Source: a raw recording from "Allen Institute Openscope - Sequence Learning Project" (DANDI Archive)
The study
Head-fixed mice on a running wheel passively watch three 2 s natural movie clips (A, B, C) while two-photon microscopy images four visual cortical areas at two depths each. Sessions in random order come before and after training on the fixed sequence A-B-C. The study asks whether cortical neurons come to predict a learned sequence, and whether this is common to several areas.

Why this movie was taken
It is one excerpt of many recordings, not chosen for its content. Awake male mouse 695164 (144 days, Cux2-CreERT2;Camk2a-tTA;Ai93), three earlier training sessions, random-order session, 17 min in. Lateromedial visual cortex (LM), 183 µm deep; GCaMP6f in upper-layer excitatory neurons brightens when a cell fires. Left: fluorescence, fixed contrast. Right: dF/F against each pixel's median in this clip, 0% black to +50% white; flickering speckle is noise. 142 frames, about 0.42 s apart (4 raw frames averaged), 1.21 µm pixels, smoothed, motion-corrected by the authors; single plane, so brief events are blurred. Stimuli change every 2 s from 0.8 s: A C B grey C A A A grey grey A A A B grey A C C A grey C B A C B C grey C C A (first 0.8 s: A). Wheel speed: near 0 until about 15 s, 3 cm/s at 15-18 s, then 13-44 cm/s to the end.

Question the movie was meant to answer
Which cells, if any, change in fluorescence, when, and does this relate to the clips, the grey screen or running?

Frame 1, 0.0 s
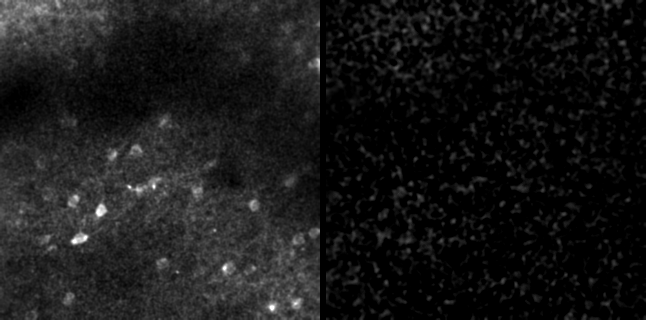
These are layer 2/3 excitatory neurons of area LM, a higher visual area driven largely by primary visual cortex. When one of them spikes, calcium enters through voltage-gated channels and binds GCaMP6f, which brightens within tens to hundreds of milliseconds and fades over roughly a second or less, so a short burst should occupy only one or a few of these averaged frames. A few dozen cell bodies lie in the plane, several as rings because the sensor fills the cytoplasm and is largely kept out of the nucleus. They sit in a hazy neuropil of dendrites and axons, with one beaded bright process among them. The broad dark band is probably the shadow of an overlying surface vessel, which would hide cells there rather than show they are silent.

Excitatory neurons in mouse visual areas typically fire sparsely and selectively, and locomotion can change their gain. The random order lets clip responses be separated from sequence expectation, though running begins later and could confound them.

Now clip A is playing to a nearly still mouse, and no soma clearly rises above its own median; dF/F is essentially speckle. The brightest cells are therefore bright at rest, through sensor expression or baseline calcium, rather than visibly responding to A.

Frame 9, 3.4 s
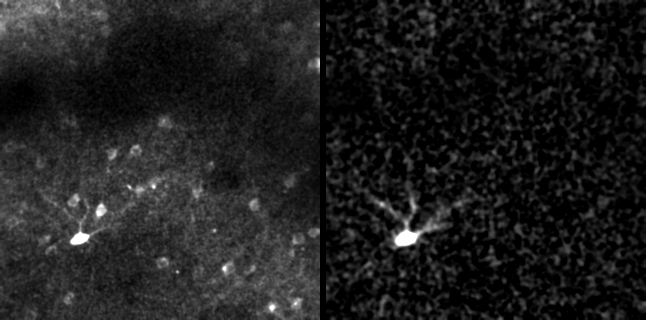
One layer 2/3 neuron has just fired strongly, probably a burst of several spikes. It sat at its median through clip A and was still there at 2.9 s, just after clip C began; by 3.4 s its soma exceeds the +50% ceiling, so the true peak is unknown. Several of its dendrites appear with it, which suggests that spikes propagated back from the soma and opened dendritic calcium channels, though synaptic or dendritic-spike calcium could contribute. At this frame rate the order of soma and dendrites cannot be resolved.

This cell was already among the brightest at rest, but its equally conspicuous neighbour stays flat, so resting brightness does not predict firing. No other soma clearly joins in; a dim one in the far corner, across the vessel shadow, flared alone at 2.5 s, late in A. The neuropil background is faintly raised, by about 3%, perhaps from weak shared input.

The mouse is still nearly motionless, so running does not explain the burst. An early scene in C might, but one event could be spontaneous; the next C, at 8.8 s, is the test.

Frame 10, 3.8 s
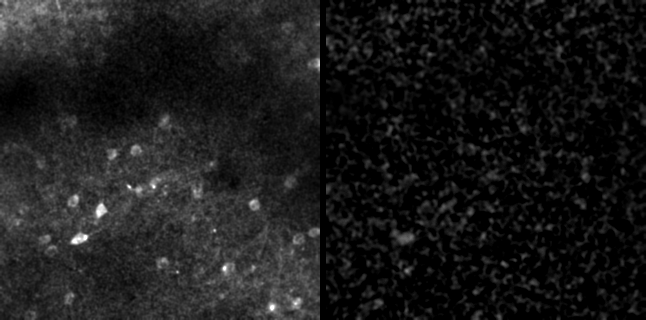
The neuron has paused or slowed its firing and is clearing calcium, although clip C still has about a second to run. In one frame its soma falls from above the +50% ceiling to roughly +20%, and its dendrites sink back into the speckle. A drop this quick fits a short burst followed by few or no spikes, with pumps and exchangers removing calcium and GCaMP6f releasing what it had bound. Thin dendrites usually clear calcium faster than the soma because they have more membrane per volume, but their signal also began weaker and would be lost in noise sooner.

The neuron is therefore not firing steadily at a high rate through C. If the clip drove the burst, the trigger was probably a brief feature rather than the clip as a whole, though whether other scenes also drive it is still open; a spontaneous burst remains possible. No neighbouring soma clearly follows. The faint neuropil rise has largely gone, so any shared input was brief.

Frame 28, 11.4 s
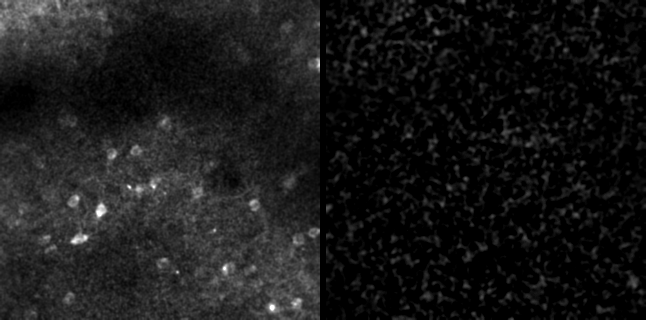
The bright neuron that fired in the first clip C is active again in the second, which supports a link to the clip. In the first C it brightens a second time at 4.2 s, so at least two bursts fall within one clip; it then returns to its median through late B and grey. In the next C, from 8.8 s, it rises by about 27% at 9.3 s and 21% at 10.1 s, a weaker pair at similar points in the clip. Two scenes in C may drive it, though two presentations are few.

Late B recruits two other neurons. A dim soma below the beaded process rises moderately at 6.3–6.7 s, and a neuron cut by the lower edge doubles its fluorescence at 6.7 s, as B ends, fading by 7.6 s. One presentation cannot separate a late scene from the clip's offset.

In grey, a long beaded process lights up along its length from 7.6 s, peaks near +70% at 8.0 s and fades by 9.3 s. Its string of bright beads fits an axon with boutons. The somata around it keep their outlines and the mouse is nearly motionless, so calcium explains it better than movement. At 10.1 s a soma in the lower far corner joins the C-active neuron.

By 11.4 s, 0.6 s into A, no soma is clearly raised. Running explains none of this.

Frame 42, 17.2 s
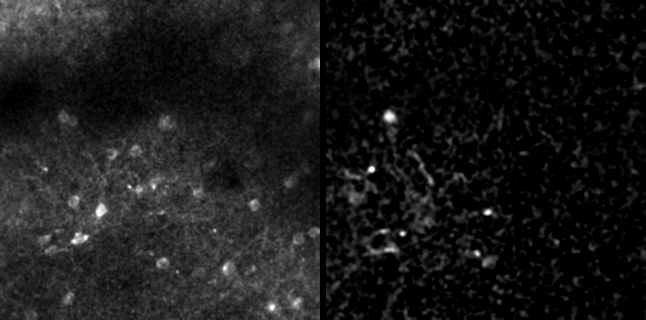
The neuron beside the vessel shadow fires each time an A clip ends. In three consecutive As it is near its median about 1.5 s into the clip, then rises by 67% at 12.6 s, 158% at 14.7 s and 163% at 16.8 s, as A gives way to A, A and grey, and falls back within about a second. The first two bursts come while the wheel is nearly still, so walking is not needed. A late scene in A or the clip's offset could drive it; the growing size might reflect arousal, since the mouse begins to walk at about 15 s, or chance.

A ring-shaped soma far below rises at 13.0 and 15.1 s, each 0.2–0.3 s into a new A, so an early scene may drive it. A dimmer soma rises slightly at 14.3 and 16.4 s, both about 1.5 s into A, so a late scene may drive that one. The C-active neuron stays quiet through these As, consistent with a preference for C.

At 17.2 s, early in grey, the shadow neuron still holds residual calcium while thin dendrites and sharp spots appear together on the near side of the field. Most somata keep their positions and brightness, so these are probably active dendrites and boutons whose somata lie outside the plane, though a small depth shift as walking began remains possible.

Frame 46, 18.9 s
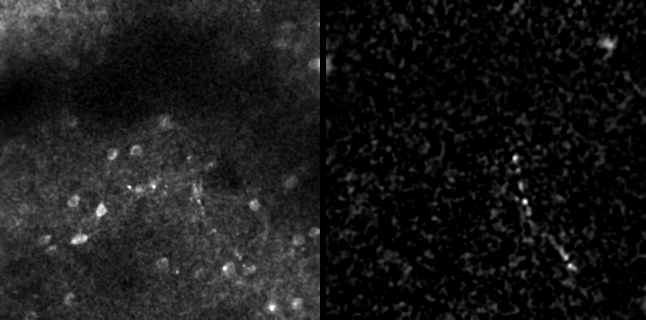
During grey, with no clip to drive it, a ring-shaped neuron in the lower field probably fires a burst. It is slightly raised at 17.2 s and passes +50% at 17.7 s with its outline intact and a short dendrite-like process lighting up beside it, which argues for calcium rather than displacement. By 18.1 s it is almost back at its median, as expected of a short burst cleared within a frame or two. The dendrites and spots of 17.2 s have also largely gone.

The mouse then breaks into a run, yet most somata stay flat: no general gain increase is visible in these first frames. One soma in the far corner, across the vessel shadow, rises by about 50% at 18.5 s and is fading at 18.9 s.

At 18.9 s, just after a second grey period begins, the long beaded process lights up again, having been faint at 18.5 s. It follows the same course as at 8.0 s, when the mouse was nearly motionless and the screen also grey, so an active axon with boutons explains it better than a running-related shift. The soma that seems to blur is one the process crosses; the other somata keep their brightness and outlines.

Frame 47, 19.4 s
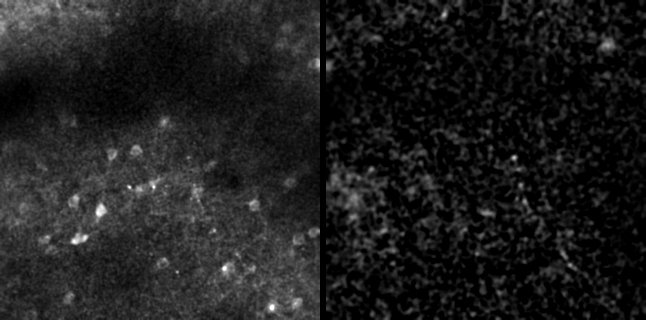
The neuropil on the near side of the field becomes diffusely brighter early in the run, by about 10% where it is strongest, while the screen is grey. No clip can be driving it, so it is probably shared input or arousal: in mouse cortex, noradrenergic and cholinergic axons become more active around the start of walking, and the cholinergic rise lasts while walking continues (PMC5105162). Nothing here reports those transmitters. The haze is weak and patchy, without a clear soma at its centre, as expected of many fine dendrites and axons. An out-of-focus cell firing just below or above the plane could also produce it. Tissue movement is less likely, because somata keep their positions, outlines and brightness.

The beaded process has partly faded within one frame, leaving a few beads and a thin lower stretch, as a brief axonal event would. The far-corner soma stays faintly raised, a slow decline that fits residual calcium or a few further spikes. No other soma clearly joins, so running still has not produced obvious widespread somatic firing.

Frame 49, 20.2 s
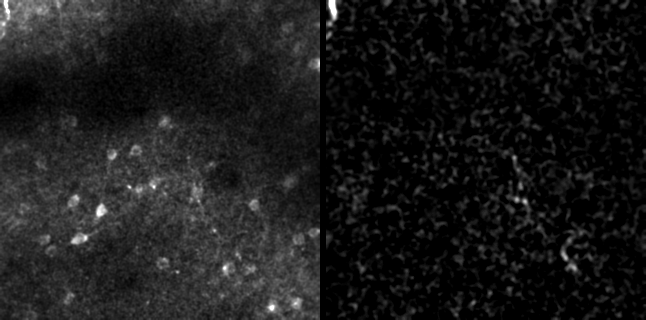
A dendrite at the field's corner, across the vessel shadow, probably fires strongly while the running mouse still faces grey. It is barely raised at 19.8 s and exceeds the +50% ceiling at 20.2 s, as a thick, elongated process with a weaker stretch below. Its parent soma is not visible, so back-propagated spikes and a local dendritic spike both fit. Somata keep clear outlines, which favours calcium over displacement, though the field's edge is where motion correction is least reliable.

The neuropil haze weakens at 19.8 s and is gone by 20.2 s. That speed suits GCaMP6f decay after brief shared input. The far-corner soma has returned to its median.

The beaded process fires again and more strongly, to about +70% at 19.8 s, a second into this grey period, then fades over the next frame, leaving a curved piece at its lower end. Its course matches the event at 8.0 s, also in grey but with the mouse nearly motionless. Repeated axonal firing therefore fits better than running-related depth shifts, and the grey screen or the end of a clip may favour it. Somatic firing is still not widespread.

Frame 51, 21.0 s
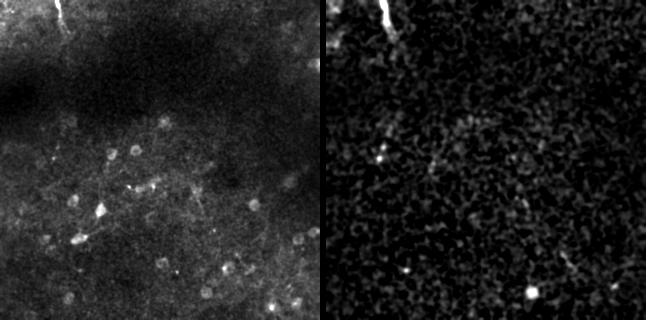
A ring-shaped neuron low in the field probably fires as clip A replaces the grey screen. It is at its median at 20.6 s and passes +50% at 21.0 s, emerging from near invisibility as a bright ring, as sensor filling its cytoplasm would show. This averaged frame follows the start of A by 0.2 s, so the rise could be a fast visual response or late grey-period firing. The neuropil rises weakly with it, by about 3–6% over much of the field, as a broad response to the returning picture might produce. Somata keep their outlines, so movement into the plane is unlikely.

The corner dendrite falls to about half its signal by 20.6 s and persists weakly, while a second process farther along the same edge, faint at 20.6 s, exceeds +50% at 21.0 s. The somata stay put, so this is not one dendrite sliding sideways; it may be another branch or another cell firing.

Two beads also brighten, with an isolated spot that lit up in earlier grey periods, probably small axonal or dendritic sites. The long beaded process fades. Most somata remain flat, including the C-active neuron.

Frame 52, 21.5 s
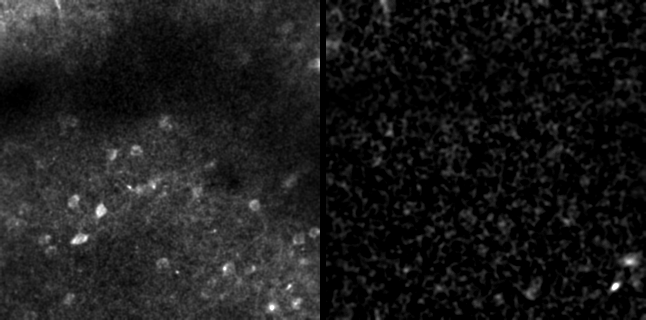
The ring-shaped neuron low in the field has largely stopped firing, although clip A has more than a second left. Its soma falls from above +50% to a faint residual ring in one frame, so it shows a brief burst at the grey-to-A transition rather than a sustained response. Other cells here, such as the C-active neuron and the ring-shaped cell that fired in grey, fell as quickly with their outlines intact, so this drop needs no movement.

Nearer the far lower corner, a short structure faintly raised at 21.0 s now exceeds +50%, growing in place over two frames, probably a dendritic segment or bouton. A diffuse patch beside it rises without a sharp soma, perhaps an out-of-focus cell or local neuropil. Either could reflect A or running.

The opposite corner's dendrite and the two beads fade, and the weak field-wide neuropil rise subsides. Most somata remain flat, so neither A nor running visibly recruits many cells.

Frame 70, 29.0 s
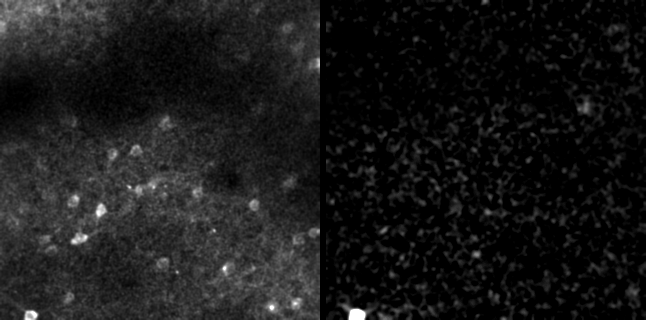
The layer 2/3 neuron beside the vessel shadow now fires at the end of each of three more A clips. It rises by about 160% with several dendrites at 22.7 s, again by 154% at 24.8 s, and by 101% at 26.9 s, where A is followed by A, A and B. The last two rises begin at 24.4 and 26.5 s, while A is still playing, so a late scene drives it better than the clip's offset or the start of the next one. It is silent in later B and early grey, and its outline stays fixed, so calcium explains this better than movement. Continuous running cannot time these bursts.

The corner dendrite fires with it at 22.7 s but not at the next two bursts, so it probably belongs to another cell. The ring-shaped soma far below rises at 23.1 and 25.2 s, 0.3–0.4 s into A as before; the ring-shaped neuron of the grey-to-A change joins weakly.

Late B again recruits the dim soma below the beaded process, at 28.2–28.6 s, together with a soma at the far margin of the shadow. The neuron cut by the lower edge begins at 28.6 s, before B ends, and reaches about +145% at 29.0 s, as it did around the end of the first B. A late B scene is therefore likely. The C-active neuron stays flat.

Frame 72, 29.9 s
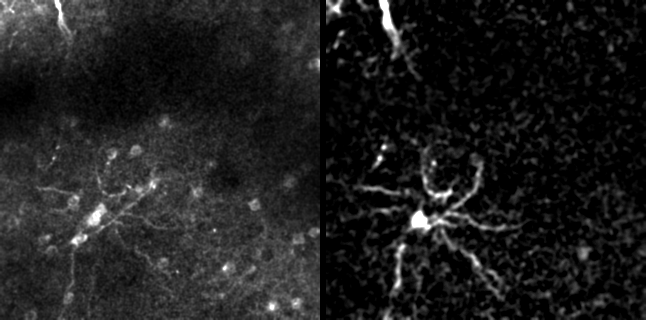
A layer 2/3 neuron fires strongly, probably a burst of spikes, while the running mouse faces grey. Its soma is flat at 29.4 s, yet by 29.9 s it exceeds +50% and at least six dendrites light up around it. Processes converging on one soma suggest spikes back-propagating into much of its basal arbor, opening calcium channels there; gaps are probably where branches leave the plane. Neighbouring somata keep their positions, so movement alone explains this poorly. The active soma lies against a resting-bright cell rather than squarely on it, so it may be a previously dim neighbour. About a second after B ended, spontaneous or running-related firing seems likelier than a fast offset response, though a delayed one is possible.

The corner dendrite passes +50% by 29.4 s, before this soma rises, and its signal extends farther along it by 29.9 s. That favours a separate cell. A short beaded strand, probably axonal, also starts earlier. The lower-edge neuron is nearly at baseline by 29.4 s, fitting a brief burst.

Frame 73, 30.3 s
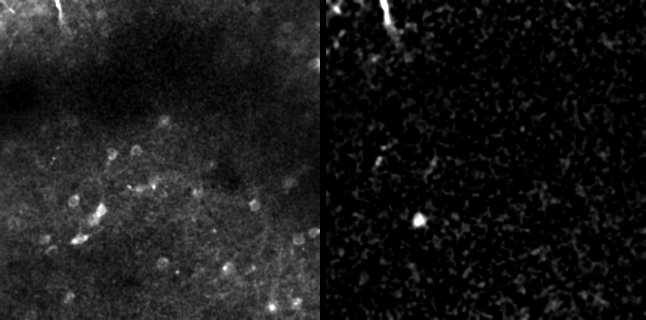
The neuron that burst at 29.9 s has probably stopped firing or slowed, and it is clearing calcium while the screen is still grey. Its dendrites nearly all sink back into the speckle within one frame, leaving a short, faint stretch or two, while its soma stays compact and near the +50% ceiling, about half its earlier rise. Thin branches have more membrane per volume, so their pumps and exchangers should empty them sooner, but their signal also started lower. The surviving soma signal, in the same place, favours a real calcium event, and the neighbouring somata have not moved.

The corner dendrite stays above +50% near the field's edge while its thinner extension fades. Having been bright since 29.4 s, before this neuron, it probably received further spikes or local input. The beaded strand weakens but persists.

No other soma clearly joins, so continued running still recruits few cells.

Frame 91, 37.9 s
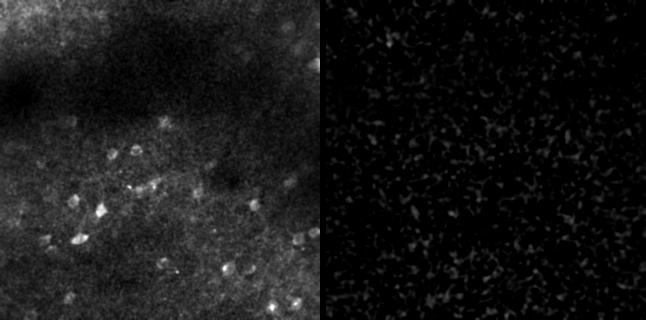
Layer 2/3 cells fire in the same order through two consecutive C clips, then the field falls quiet while the mouse keeps running. In the first C, from 32.9 s, the C-active neuron rises moderately at 33.2 s, a process at the near edge at 33.7 s, a soma cut by the far edge at 34.1–34.5 s, and a cell in the corner across the shadow at 34.9 s. In the second, they follow at 35.3, 35.8, 36.2 and 37.0 s. The delays from clip onset, about 0.3–0.4, 0.8–0.9, 1.2–1.6 and 2.0–2.1 s, barely change, so each cell is probably driven by a different scene. Running is not needed for the C-active neuron, which fired in C before the mouse moved, but the other three were silent in those still Cs.

The neuron that burst in grey is back at its median by 31.1 s. At that moment, as grey gives way to A, the corner dendrite brightens again and the ring-shaped neuron low in the field passes +50%, as it did at the grey-to-A change at 21.0 s. At 32.8 s, at the end of A, the neuron beside the vessel shadow rises by about 165% with one long dendrite, while the corner dendrite stays dark, which fits separate cells.

By 37.9 s, in A, no soma is clearly raised.

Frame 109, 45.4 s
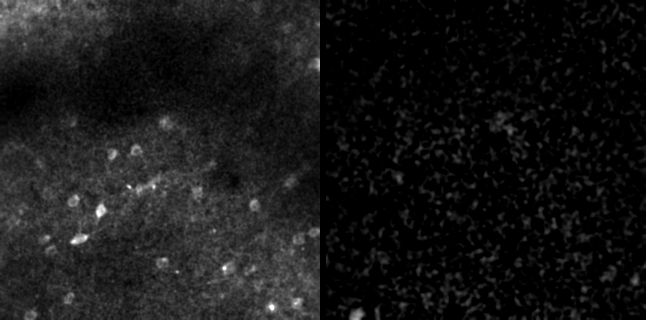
The layer 2/3 cells keep firing singly and briefly, each at its own point in a clip, while the mouse runs. The neuron beside the vessel shadow, flat 1.4 s into A, rises by about 88% at 38.7 s as A ends and is at its median by 40.0 s, as late A predicts. The rest of grey brings no clear somatic firing, so running alone does not sustain it.

Clip C from 40.9 s repeats the earlier order: the C-active neuron exceeds +50% with dendrites at 41.2 s, together with a weaker soma above the beaded process; the near-edge process and its diffuse patch, perhaps an out-of-focus soma, follow at 41.7 s; the far-edge soma rises weakly at 42.1–42.5 s; and the corner cell across the shadow fires at 42.9 s as B begins. The C-active neuron has so far responded in every C.

B has its own late sequence. The dim soma below the beaded process and the soma at the shadow's far margin rise at 44.6 s, and the lower-edge neuron starts then and reaches about +170% at 45.0 s, 2.1 s after B began. Its signal at 45.4 s, in A, is the tail of that burst. Having fired around the end of every B so far, it probably responds to a late B scene.

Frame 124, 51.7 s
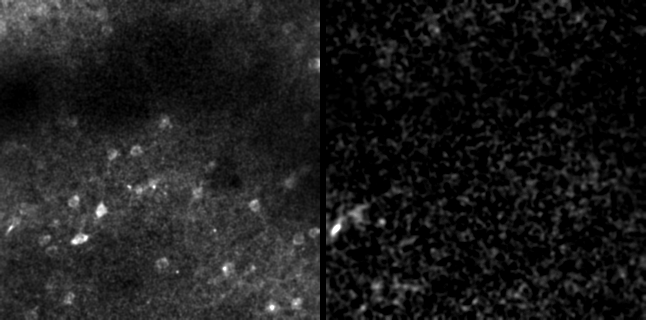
Late B again drives its own cells, and C follows with its usual order. The dim layer 2/3 neuron below the beaded process passes +50% as a compact soma at 50.5 s, 1.6 s into B, as in the three earlier Bs. The lower-edge neuron follows with about +154% at 50.9 s, as B gives way to C, and fades by 51.7 s. It has now fired around the end of all four Bs, with the mouse still once and running three times, so a late scene in B is a plausible drive.

In the C from 50.9 s, the C-active neuron exceeds +50% at 51.3 s and is back near its median at 51.7 s, when the near-edge process exceeds +50% beside its diffuse patch and a small spot, 0.8 s into the clip.

The earlier C, from 46.9 s, brought weaker responses: the C-active neuron rose only about 15% at 47.1 s, the near-edge process stayed flat and the far-edge soma rose slightly at 48.4 s, but the corner cell fired at 48.8–49.2 s, around the C-to-B change. Response size therefore varies between identical clips. Just before it, at 46.7 s, the neuron beside the vessel shadow fired again at the end of A.

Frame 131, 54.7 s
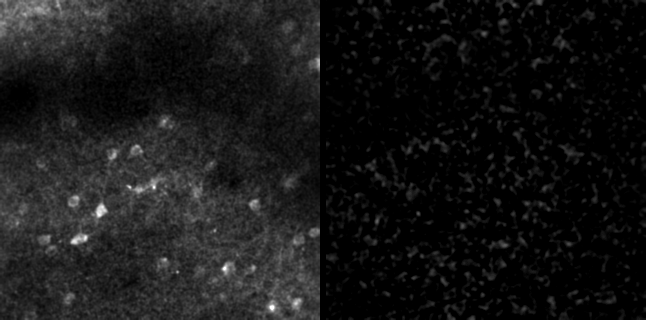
Layer 2/3 activity subsides as clip C gives way to grey, although the mouse keeps running. The near-edge process and its diffuse patch fall from above +50% to a faint residue by 52.2 s, with C still playing, and are gone by 52.6 s. This fits a short burst, with calcium cleared within a frame or two, rather than firing throughout C.

At 52.2 s, 1.3 s into C, the soma cut by the far edge beside the vessel shadow rises moderately, then returns to its median by 52.6 s. It has risen 1.2–1.6 s into each C since running began, so a later scene probably drives it, although its position at the edge calls for caution.

During grey, a line of spots brightens at 53.4–53.9 s and vanishes by 54.3 s. They lie along the beaded process that lit up at 8.0 and 18.9–19.8 s, so this is probably the same axon firing more weakly. All three episodes fall in grey, with the mouse still or running, which hints that the blank screen or the end of a clip favours it; two other grey periods, from 28.9 and 38.9 s, brought nothing. By 54.7 s, around the grey-to-C change, no soma is clearly raised, so running alone does not sustain visible firing here.

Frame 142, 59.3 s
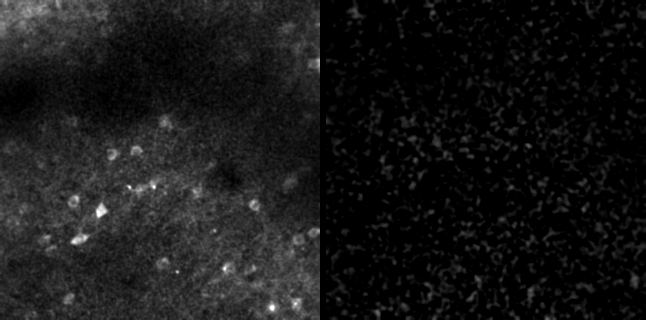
Different layer 2/3 cells respond at different points within clip C, and two consecutive Cs repeat much of the order. The C-active neuron rises moderately at 55.1–55.5 s in the first C, with a weaker soma above the beaded process at 55.1 s, and is near its median by 56.0–56.4 s. It then exceeds +50% at 57.2 s, 0.3 s into the second, fades to a residue by 57.6 s and is flat in A. A brief early scene remains its likely main drive, and the second rise, no smaller than the first, gives no sign of adaptation.

The near-edge process follows in both, at 56.0 s and at 57.6–58.1 s, about 0.7–1.2 s after each onset, with its diffuse patch.

The soma cut by the far edge rises at 56.4 s, is quiet at 57.2–57.6 s, then rises more strongly at 58.5 s: about 1.5 and 1.6 s into each C. With its earlier events, this strengthens a late-C drive over edge motion. The corner cell across the shadow comes last, at 58.9 s as C gives way to A, though it was silent after the first C. Running, continuous throughout, cannot explain this order. By 59.3 s, in A, no soma is clearly raised.

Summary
Layer 2/3 excitatory neurons in LM fire sparsely and briefly, but several do so at repeatable moments in a clip. A short burst opens calcium channels, GCaMP6f brightens in the soma and often in the dendrites, and the signal clears within a few frames. Most somata stayed near their medians.

Clip C: a resting-bright neuron rose early in all nine presentations (first 3.4 s, +49%; weakest 47.1 s, +15%). During running a near-edge process followed in six of seven Cs, a far-edge soma in all seven, and a corner cell around the end of five. Clip A: the neuron beside the vessel shadow fired at the end of nine consecutive presentations (12.6, 14.7, 16.8, 22.7, 24.8, 26.9, 32.8, 38.7 and 46.7 s), and a ring-shaped soma rose early in most. Clip B: a dim soma rose late in all four, and a lower-edge neuron more than doubled its fluorescence around the end of each (6.7, 29.0, 45.0, 50.9 s).

Grey brought unrepeated bursts at 17.7 and 29.9 s and a beaded, probably axonal process at 8.0, 19.8 and 53.9 s. Early running brought a brief neuropil haze (19.4 s) but no widespread somatic firing; tissue stayed in register to within about 0.4 µm sideways, with no clear sign of depth shifts.

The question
Yes, for a small set of cells: nine structures changed with a particular clip and moment, each with a regularity that random reassignment of clip labels matched in fewer than 1% of trials (uncorrected for testing 16). The resting-bright C neuron, the shadow neuron (late A) and the lower-edge neuron (late B) did so with the mouse still and running, so running is not required. The shadow neuron's rise began before A ended at 24.4 and 26.5 s and occurred whether A, B, C or grey followed, which favours a late scene over offset or the next clip. Grey contained bursts too, so some firing needs no concurrent clip. Running may gate other cells: the near-edge process, far-edge soma and corner cell were silent in the two still Cs. With one running onset, time and running cannot be separated. The order was random and responses did not depend obviously on the preceding clip; one minute cannot test learned prediction.

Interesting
1. Cells tile clip C: the resting-bright neuron at 0.2–0.6 s, the near-edge process at 0.7–1.2 s, the far-edge soma at 1.2–1.6 s and the corner cell at about 2 s. Fairly sure of the order. V1 neurons likewise respond to natural movies in sparse, precisely timed episodes (PMC8397750). Shuffle or freeze the scenes to find each drive.

2. Some responses outlast training and stillness, others may not. In another recording of what appears to be the same field, eight days earlier, before training and with the mouse still, the C neuron rose in all seven testable Cs and the lower-edge neuron around the end of all nine Bs, but the shadow neuron rose late in only two of six As and the near-edge process in none of seven Cs. Running, training, or a slightly different plane could explain the difference. Running-speed tuning varies widely among cells in mouse visual areas, including LM (PMC8967903). A guess as to cause; compare still and running trials within one session.

3. The beaded process fired only in grey, still and running alike, but in three of six grey periods. It may be an axon favoured by blank screens or clip offsets. Low confidence. Vary grey duration and repeat.

4. A corner dendrite fired without a visible soma (21.0, 29.4–31.1 s), mostly without the shadow neuron. Local spike or a hidden soma; low confidence. Image several planes.

